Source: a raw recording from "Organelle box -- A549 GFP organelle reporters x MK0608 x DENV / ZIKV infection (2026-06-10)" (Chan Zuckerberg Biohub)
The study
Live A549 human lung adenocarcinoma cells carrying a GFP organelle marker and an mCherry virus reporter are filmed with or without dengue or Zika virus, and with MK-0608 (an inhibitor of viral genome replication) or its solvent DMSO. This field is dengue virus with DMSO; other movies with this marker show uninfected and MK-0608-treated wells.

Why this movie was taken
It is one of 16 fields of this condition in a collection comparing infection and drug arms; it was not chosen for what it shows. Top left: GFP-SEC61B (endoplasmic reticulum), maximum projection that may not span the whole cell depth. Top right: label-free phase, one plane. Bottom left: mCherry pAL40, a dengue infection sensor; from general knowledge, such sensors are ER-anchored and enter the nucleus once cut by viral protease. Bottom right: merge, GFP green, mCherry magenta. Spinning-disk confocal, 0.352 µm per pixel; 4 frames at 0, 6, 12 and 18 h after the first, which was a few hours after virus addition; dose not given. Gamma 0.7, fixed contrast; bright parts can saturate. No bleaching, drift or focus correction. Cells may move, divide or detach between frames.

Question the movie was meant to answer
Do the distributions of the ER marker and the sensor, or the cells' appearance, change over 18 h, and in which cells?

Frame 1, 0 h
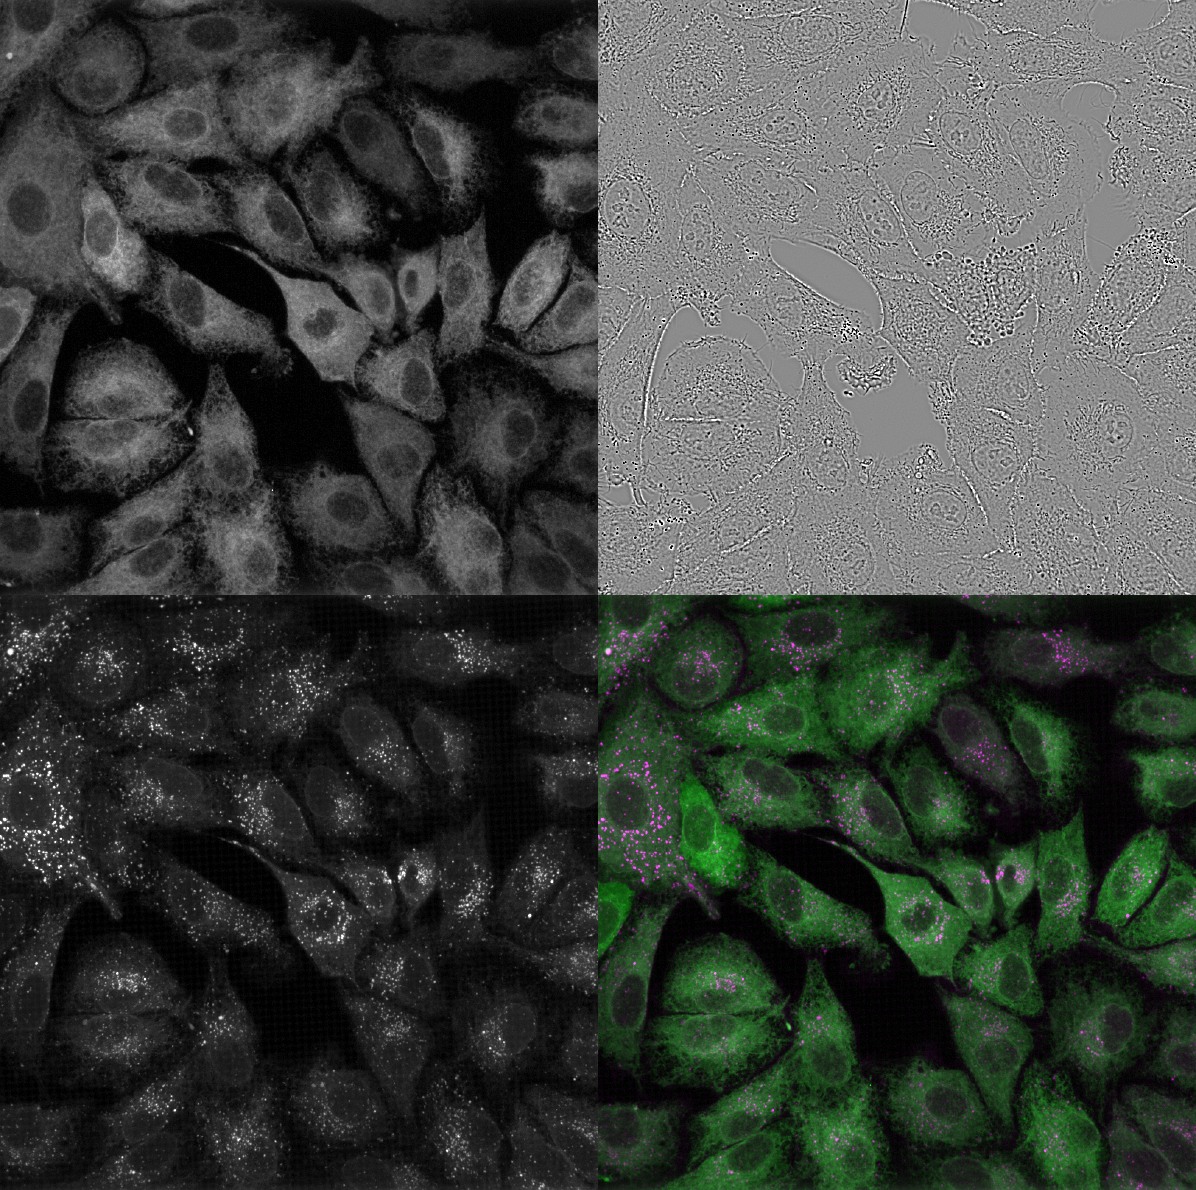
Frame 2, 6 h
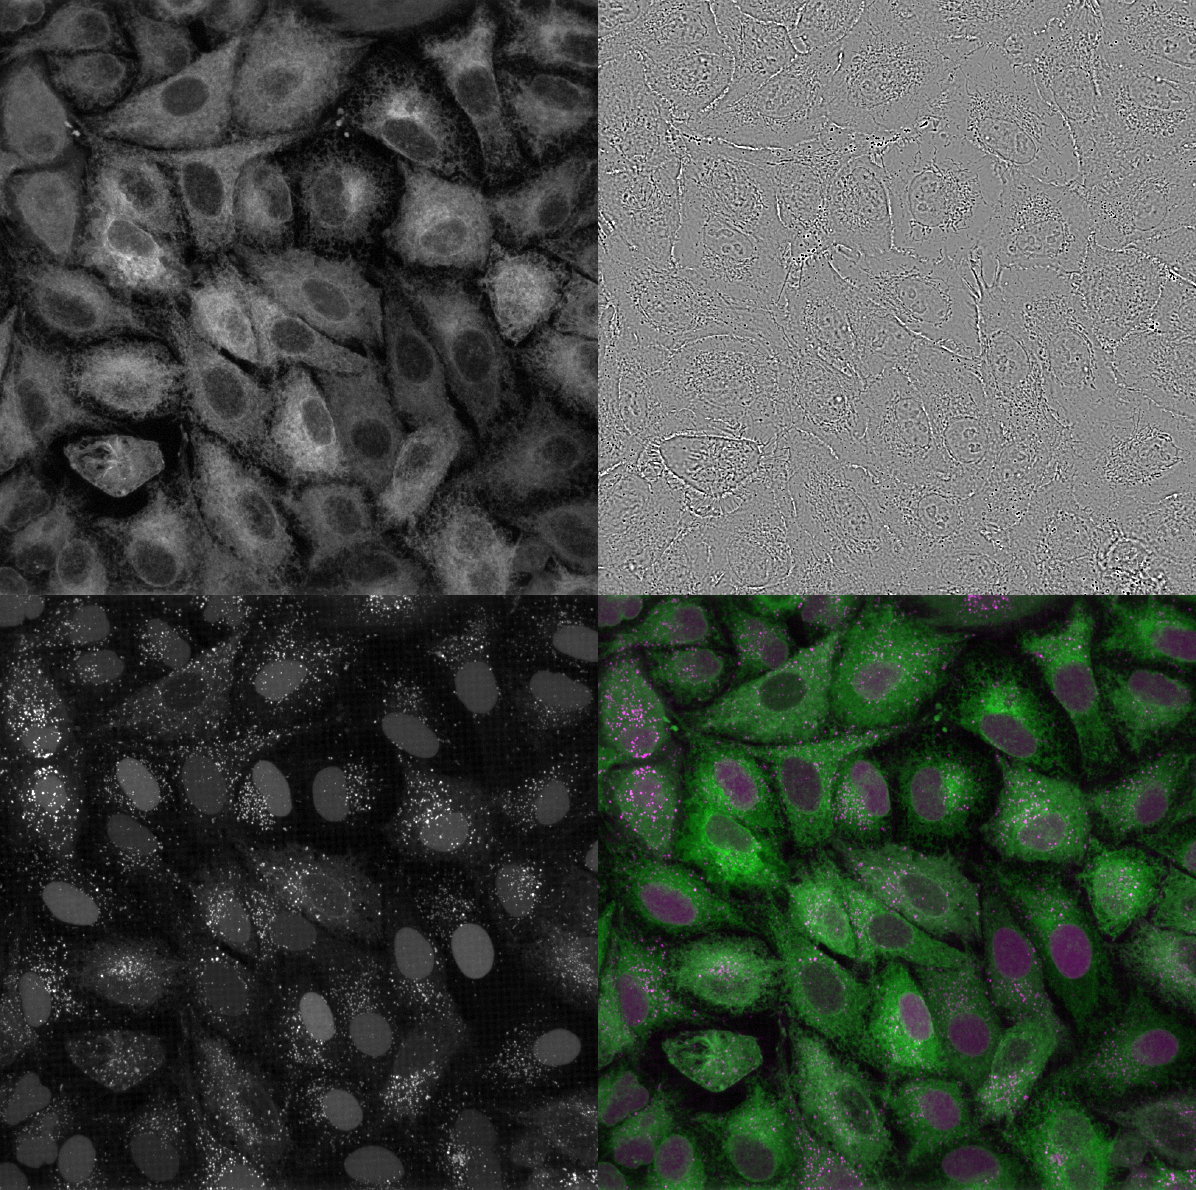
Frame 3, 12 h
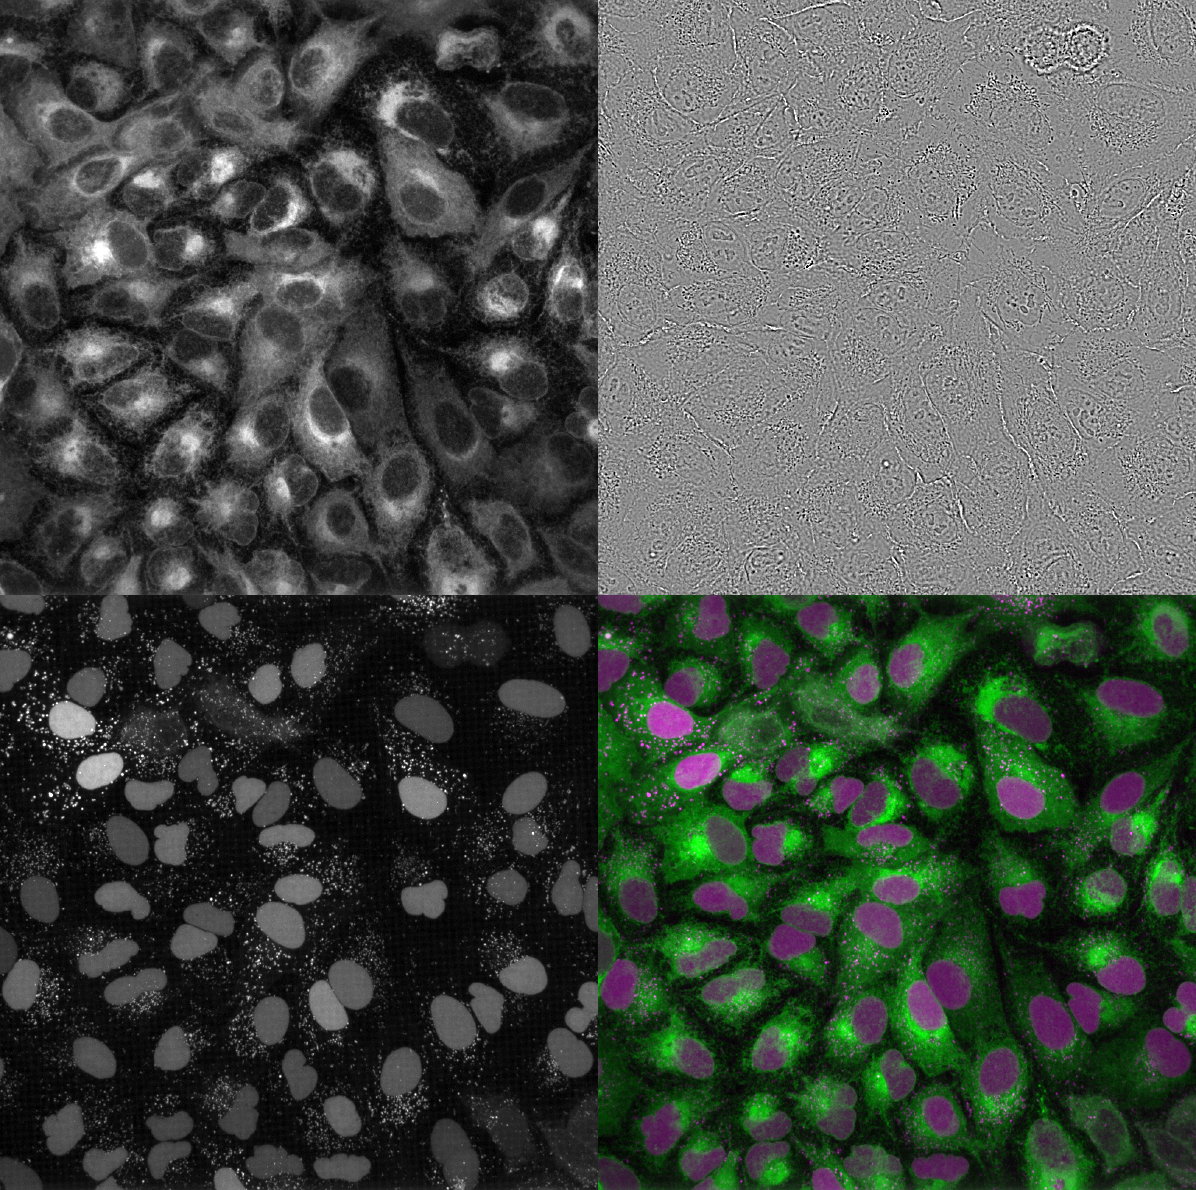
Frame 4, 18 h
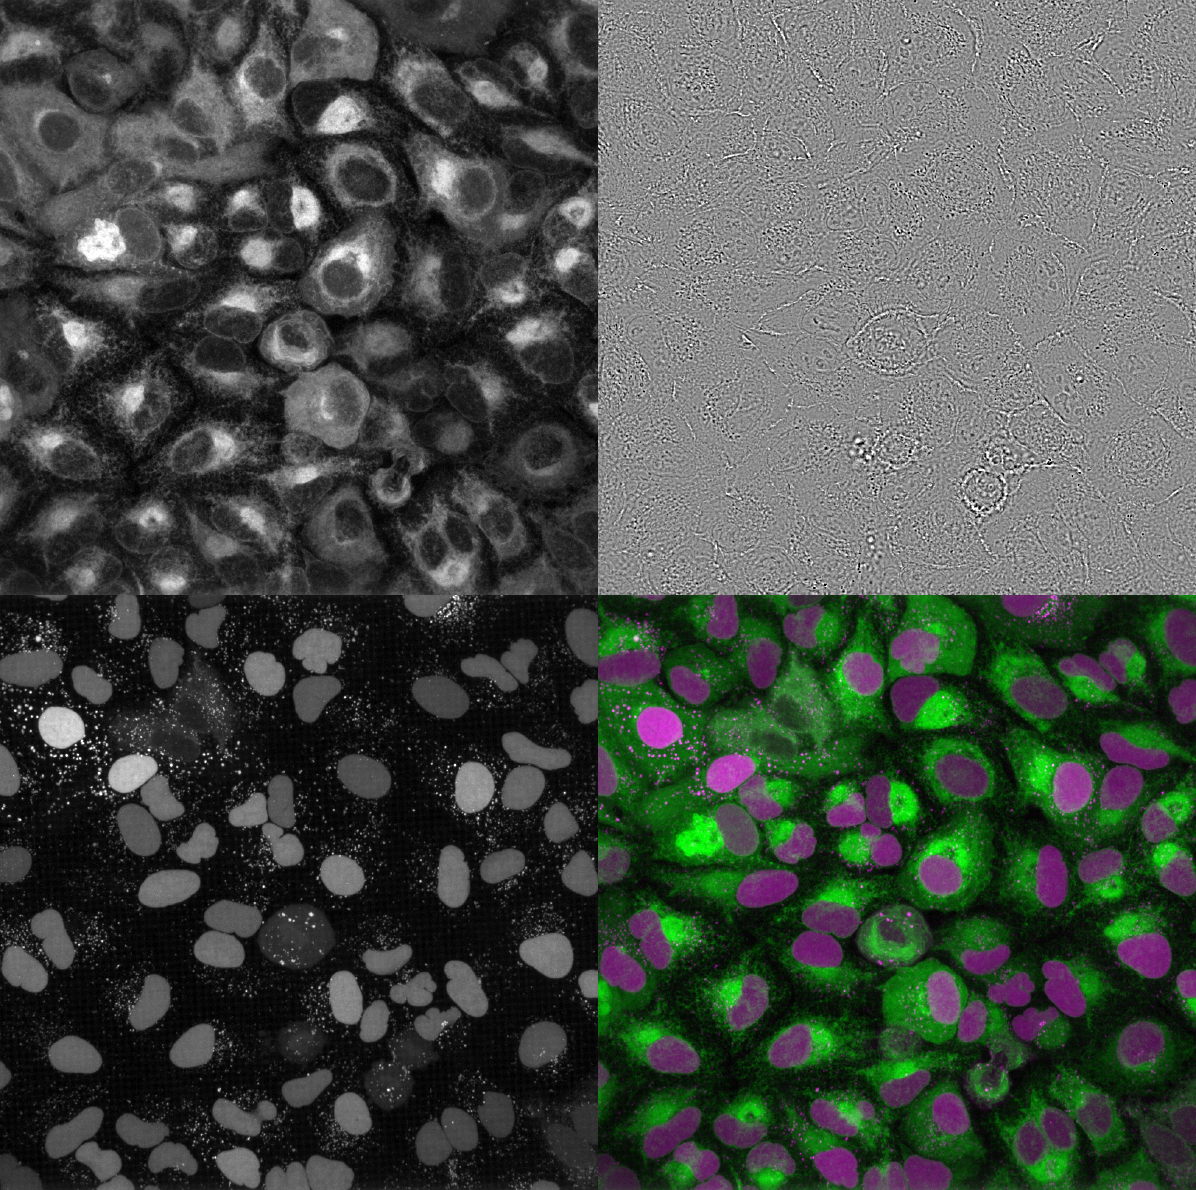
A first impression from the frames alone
Nuclei become indented, kidney-shaped or multilobed, often with the SEC61B mass seated in the hollow. Seen: sensor-filled nuclei at 12 and 18 h are often bent or lobed, with dense ER commonly on the concave side, whereas most 0 h nuclei are smooth ovals. Inference: compacted ER, or a cytoskeletal cage or centrosome-directed pull, could deform the nucleus; alternatively the ER settles where a nucleus is already bent. Uninfected and drug-treated cells can also have indented nuclei, so the association between hollow and mass is the informative feature, not indentation itself.

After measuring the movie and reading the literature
Lobed nuclei face dense ER, drug-treated cells too
In one dengue-infected well, 26 of 84 measured lung-cell nuclei had a hollow and in 18 of those 26 the densest endoplasmic reticulum lay near it, but 8 of 13 hollowed nuclei in a drug-treated infected well, which lacked most of the dense masses, showed the same arrangement.

What is missing comes first. The decisive tests, whether the mass precedes the hollow and whether lobing exceeds that of density-matched uninfected cells, could not be run: frames are 6 h apart and uninfected nuclei carry no nuclear label. Cause is untested, and 'become' indented is not shown, because nuclei were unlabelled at 0 h.

What is seen: dengue-infected A549 cells in well C1 gather ER into a bright mass beside the nucleus by 12-18 h. At 18 h 16 of 48 nuclei in the main field had a hollow of at least 1 µm (10 of 48 after strict removal of sensor puncta), with the ER peak near it in 10 of 16. At 12 h this was 6 of 11, not above chance, although the rank test was positive. C1_1 repeats it, 8 of 10.

The useful control is infected cells with MK-0608: the sensor still enters nuclei but dense masses are largely missing. There 8 of 13 hollows lay near the ER peak, with the same mean rank as infected cells (0.88). Numbers are small (7 after strict cleaning), so the arms are indistinguishable rather than equal. Uninfected wells also contain lobed nuclei with one-sided ER, by unblinded eye. The association therefore is not shown to be specific to infection.

Evidence for a push: strict solidity below 0.93 in 18/84 infected versus 3/54 drug nuclei (p=0.014), 10/28 versus 2/28 indented in the brightest versus dimmest ER third, and a greater ER excess in infected hollows. Evidence against: hollows 20/84 versus 7/54 (p=0.13), unchanged medians, 12 of 25 nuclei smooth beside the brightest ER, solidity also tracking neighbour distance (rho 0.30), and loss of significance if a few missed drug-arm nuclei are restored. My first direction test was negative; the better one is exploratory.

Maximum projection can lay ER over or beside a nucleus, and any hollow sits in perinuclear cytoplasm, so part of the association is geometric. Lobed outlines themselves are clear in the sensor channel. One well per arm makes all p values optimistic.

I favour a baseline arrangement made conspicuous by infection. The record says nothing on nuclear shape. One-sided flavivirus clusters with vimentin and microtubule cages in A549 are known (PMC13288479); only a possible modest excess of lobing would be new.

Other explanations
Shares below overlap, since causes can coexist.
1. The ER mass or a cytoskeletal cage pushes in the nucleus (about 25%). For: the three infection-specific measurements listed as 'against' above. Against: hollow-faces-ER also in the drug arm; ER peak vs depth rho 0.18, p=0.10 in infected; prominence vs depth rho 0.34 infected and 0.37 drug, so no stronger with a mass. Decisive test (mass before hollow; nocodazole or vimentin loss) cannot be run here.
2. Crowding or cell thickness (about 40% as a main contributor to the excess lobing). For: measured infected nuclei are closer together (24 vs 29 µm to three nearest) and solidity falls with proximity (rho 0.30, p=0.005). Against: not significant in drug (rho 0.17, p=0.22). Spacing uses measured nuclei only, so dropped cells bias it; density-matched comparison not done.
3. Abnormal mitosis, multinucleation or early death in some cells (about 15%). For: small multilobed nuclei near rounded cells at 18 h. Not resolved at 6 h.
4. Measurement artefact (inflates, does not create). Merged contacts, sensor puncta, maximum-projection overlap, and a geometric bias that puts any hollow in perinuclear cytoplasm. Strict cleaning cut drug hollows from 13 to 7 and infected from 26 to 20. Lobes are plain by eye, so not the whole effect.
5. MK-0608 itself alters nuclear shape: not excluded; uninfected nuclei were not segmented.

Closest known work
Nearest that I opened: PMC13288479 (by keyword, passages only). ZIKV and WNV in A549: replication vesicles cluster on one side of the nucleus at the MTOC, vimentin-caged, with a microtubule cage round the cluster and nucleus. Same: A549, one-sided juxtanuclear flavivirus mass. Differs: not dengue, not live SEC61B; no nuclear deformation in the passages returned. Left as new: only a possible modest excess of lobed nuclei in dengue, unproven.
PMC10754076 (opened by keyword, no match; abstract): flaviviruses concentrate ER in perinuclear main replication compartments, described as independent of microtubules. Same: ER compaction. Differs: nuclear-shape words absent.
PMC9640912 (opened by keyword): live dengue reporter with nuclear signal and rising perinuclear ER; no nuclear-shape passage returned.
PMC12968617 (opened by keyword): vimentin cage in DENV/ZIKV; only 'cage' passages and cell-line text returned.
PMC13517270, PMC8435300 (opened by keyword): ZIKV juxtanuclear compartments/ER; no match for indentation words.
PMC4350100 (not opened, abstract): nuclear lobulation from mislocalised microtubules after YB-1 loss.
Figures could not be viewed, so a published image may show hollowed nuclei without words.

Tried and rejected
Automatic watershed splits cut lobed nuclei wrongly and took contacts for hollows; replaced by hand-seeded splits. The first direction test (centroid sectors) found no significant association (main 7/16 within 60 degrees, p=0.26; C1_1 6/13, p=0.24); dropped because the sector mixed in neighbours' ER and the splits were faulty. That choice followed sight of the result, so the later positive test is exploratory. 
Not run: segmentation of uninfected nuclei (no nuclear sensor; SEC61B shadow unclear), density-matched comparison, tracking of mass before hollow (6 h gaps), blinded scoring.

